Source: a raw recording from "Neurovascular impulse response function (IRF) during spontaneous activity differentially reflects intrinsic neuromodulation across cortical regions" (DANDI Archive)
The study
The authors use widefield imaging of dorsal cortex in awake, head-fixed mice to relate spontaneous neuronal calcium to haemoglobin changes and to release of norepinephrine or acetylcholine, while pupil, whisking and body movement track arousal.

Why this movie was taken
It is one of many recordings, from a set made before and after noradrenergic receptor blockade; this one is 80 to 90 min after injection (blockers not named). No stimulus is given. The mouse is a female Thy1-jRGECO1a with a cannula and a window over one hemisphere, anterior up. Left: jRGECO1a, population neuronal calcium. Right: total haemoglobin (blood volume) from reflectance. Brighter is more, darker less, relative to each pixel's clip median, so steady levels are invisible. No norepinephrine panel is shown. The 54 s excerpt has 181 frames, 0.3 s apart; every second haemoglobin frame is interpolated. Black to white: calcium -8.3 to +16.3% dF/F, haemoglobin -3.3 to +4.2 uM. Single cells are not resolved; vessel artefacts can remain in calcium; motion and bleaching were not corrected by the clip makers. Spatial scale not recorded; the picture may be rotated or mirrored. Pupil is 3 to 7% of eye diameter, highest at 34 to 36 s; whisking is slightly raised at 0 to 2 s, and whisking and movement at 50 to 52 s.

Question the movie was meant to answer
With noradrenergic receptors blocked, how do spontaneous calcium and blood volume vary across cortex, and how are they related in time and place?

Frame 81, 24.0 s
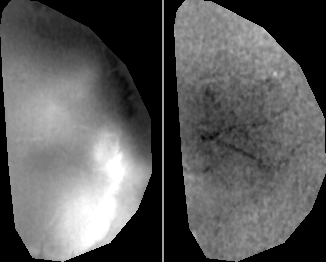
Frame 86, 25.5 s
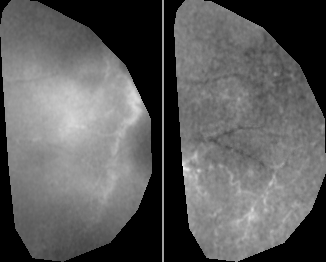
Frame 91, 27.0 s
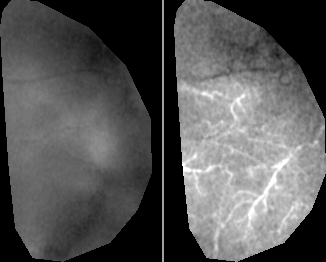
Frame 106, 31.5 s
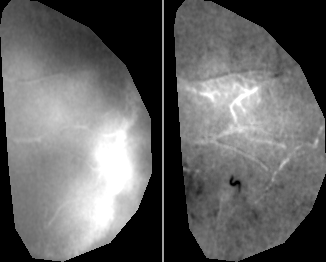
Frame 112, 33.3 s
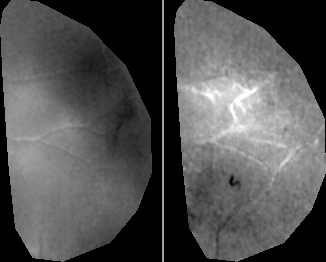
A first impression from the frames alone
Bursts of similar peak calcium are followed by very different trunk filling, so the response may depend on repeated firing or recent vascular history. Seen: the posterior/lateral burst at 24.0 s, followed by further bursts to 26.4 s, precedes very strong trunk filling at 27.6 s. The lateral pair at 44.4 and 45.3-45.9 s precedes the fullest trunk at 47.4-47.7 s. The 31.5 s burst also exceeds the display maximum and covers the same territory, but the trunk is only modestly bright at 33.3-35.4 s and lateral branches are already dark by 36.9 s. The 14.7 s burst is followed only by a return to about median at 16.2-16.8 s. Inference: arterioles may integrate closely spaced bursts, may be partly refractory after recent dilation, or may start from different tone. A moderate average correlation of about 0.5 could hide this history dependence. Firing also continued in parts of this territory to 33.0 s, so burst duration alone is not an obvious explanation.

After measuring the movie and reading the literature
Blood filling only partly follows summed brain activity
Bursts of brain activity with comparable or even higher peaks were followed by very different filling of one surface artery; adding activity up over a few seconds predicts five of six fillings in this movie to within 1 uM, but misses the largest one, and a vessel 'memory' was neither shown nor fully excluded.

The first reader noticed that bursts of similar brightness were followed by very different filling of one artery-like trunk, and suggested repeated firing, refractoriness or different tone. The test that was to settle this came out against a purely linear account: one kernel does not predict all four responses equally. The 44 s group is underpredicted, 2.76 uM observed against 0.58 when left out.

The observation itself is real. The trunk reached +0.45, +3.30, +1.90 and +3.39 uM after the 14.7, 24, 31.5 and 44 s events, while territory calcium peaked at 12.1, 9.95, 11.5 and 7.2%. Clipping lowers some values, and interpolation does not matter.

Summed activity explains a good part. A kernel peaking about 2.5 s after calcium gives R2 0.76, beyond 200 of 200 surrogates. It comes within 1 uM at 5 of 6 fillings in this movie, but only 2 of 5 in the same mouse's other blockade movie; swapping kernels gives 5 of 6 and 3 of 5. Its account of 24 against 31.5 s is incomplete: left-out territory peaks are 2.92 and 2.69 against 3.30 and 1.90 observed, and the rise is too small at 24 s and too large at 31.5 s. A simple +/-2 s sum is equal for both. Posterior calcium alone predicts both peaks (3.34, 1.87), but it is one of several regions tried and does not separate them with the sister kernel. The mismatch is within linear-plus-noise expectation, p=0.32.

The signs of these errors are those of refractoriness, so it is not dismissed. Yet three tests do not support it: a history-free null reproduces the dependence on starting volume, residuals barely follow earlier volume, and a history gain does not transfer between the movies. With 12 bursts from one mouse, a modest effect could be missed.

For the 44 s excess, activity was weighted to the lateral rim, and a sister-trained regional model predicts 2.20 of 3.39 uM in the proximal trunk, but 1.37 of 2.76 overall and 0.42 when fitted within this movie with the event left out. The sister movie also has an unpredicted filling at 50.7 s (2.93 against -0.42), preceded by a lateral burst. Activity outside the window and slow vascular drive remain unseparated. The excess is unusual for that chosen window (p=0.005), not for the largest residual anywhere (p=0.16).

Nearest opened paper is PMC10592480, which describes gamma-kernel coupling with the same indicator. The impulse response is the source study's own subject; its paper was unavailable. Seen: unequal filling and partial linear prediction, one mouse. Untested: cause.

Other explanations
1. Refractoriness or history-dependent gain, about 12%. For: 31.5 s followed dilation and rose less than predicted; 24 and 44 s started low and rose more; raw rise against starting volume r=-0.66, n=12. Against: a history-free null gives the same start dependence (partial r -0.72, null median -0.77; prior 10 s -0.53, null 5-95% -0.64 to 0.10); residual against HbT 3-13 s earlier r=-0.19 and -0.20; a history-gain term moves test R2 from 0.31 to 0.35 in one direction and 0.73 to 0.17 in the other, with unstable coefficients. Twelve events cannot exclude a modest effect.
2. Location or drive at/beyond the lateral edge, about 40% as contributor. For: 42-47.4 s activity was rim-weighted (20.7 against 9.0 and 10.2) and a sister-trained regional model predicts proximal 2.20 of 3.39 uM. Against: that model gives only 1.37 of 2.76 for the whole trunk; the same model fitted within this movie with the event left out gives 0.42 (proximal 0.94 of 3.39); main-to-sister transfer is poor (R2 0.13); rim calcium alone gives 0.68. Tissue outside the window is unseen.
3. Slow vascular or other-cell drive, about 35% as contributor. For: sister-movie filling at 50.7 s is 2.93 observed, -0.42 predicted; sister trunk spectrum peaks near 0.095 Hz. Against: a lateral burst at 46.8 s precedes it.
4. Clipping, motion or imperfect haemoglobin correction as whole cause, about 5%.
5. Arousal or residual neuromodulation: pupil highest at 34-36 s; no NE channel; untestable here.
Contributors overlap, so figures do not sum to 100.

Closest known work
Nearest opened: PMC10592480, widefield Thy1-jRGECO1a and HbT in awake mice. Same: neural events precede HbT rises, consistent with linear convolution with a gamma-shaped HRF; it also notes other possible influences on haemodynamics. Different: no blockade, single-artery or burst-history test in the passages read. Left as new: at most one underpredicted filling here and one in the sister movie, cause unknown.
PMC9780254 (opened): dilation grows with sustained stimulation through an astrocyte-dependent late phase; evoked, 5 and 30 s, two-photon diameter.
PMC7758068 (opened, passages): large blood-volume changes and stronger neural-HbT coherence in NREM; sleep was not scored here.
PMC7481125 (search abstract only): retrograde pial dilation.
PMC11002944 (search abstract only): depression of neural and haemodynamic responses to microstimulation.
PMC5816345 (Winder 2017; not available; title seen in a reference list): weak resting neural-haemodynamic correlations.

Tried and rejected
- Undershoot kernel: R2 0.81, but left-out 31.5 s worsens (2.34 against 1.13) and 44 s stays low (0.71).
- Whole-cortex calcium R2 0.55; rim calcium R2 0.56.
- +/-2 s calcium sum: equal for 24 and 31.5 s, so rejected as the explanation of that pair.
- Regional model: 44 s remains underpredicted.
- History term, additive or gain: no transferable benefit.
- Earlier statement that the 24-versus-31.5 s contrast is mostly predicted: withdrawn for peak and rise after a check.
- Not possible: vessel diameter (median removed), full 10 min recording, tissue outside the window.

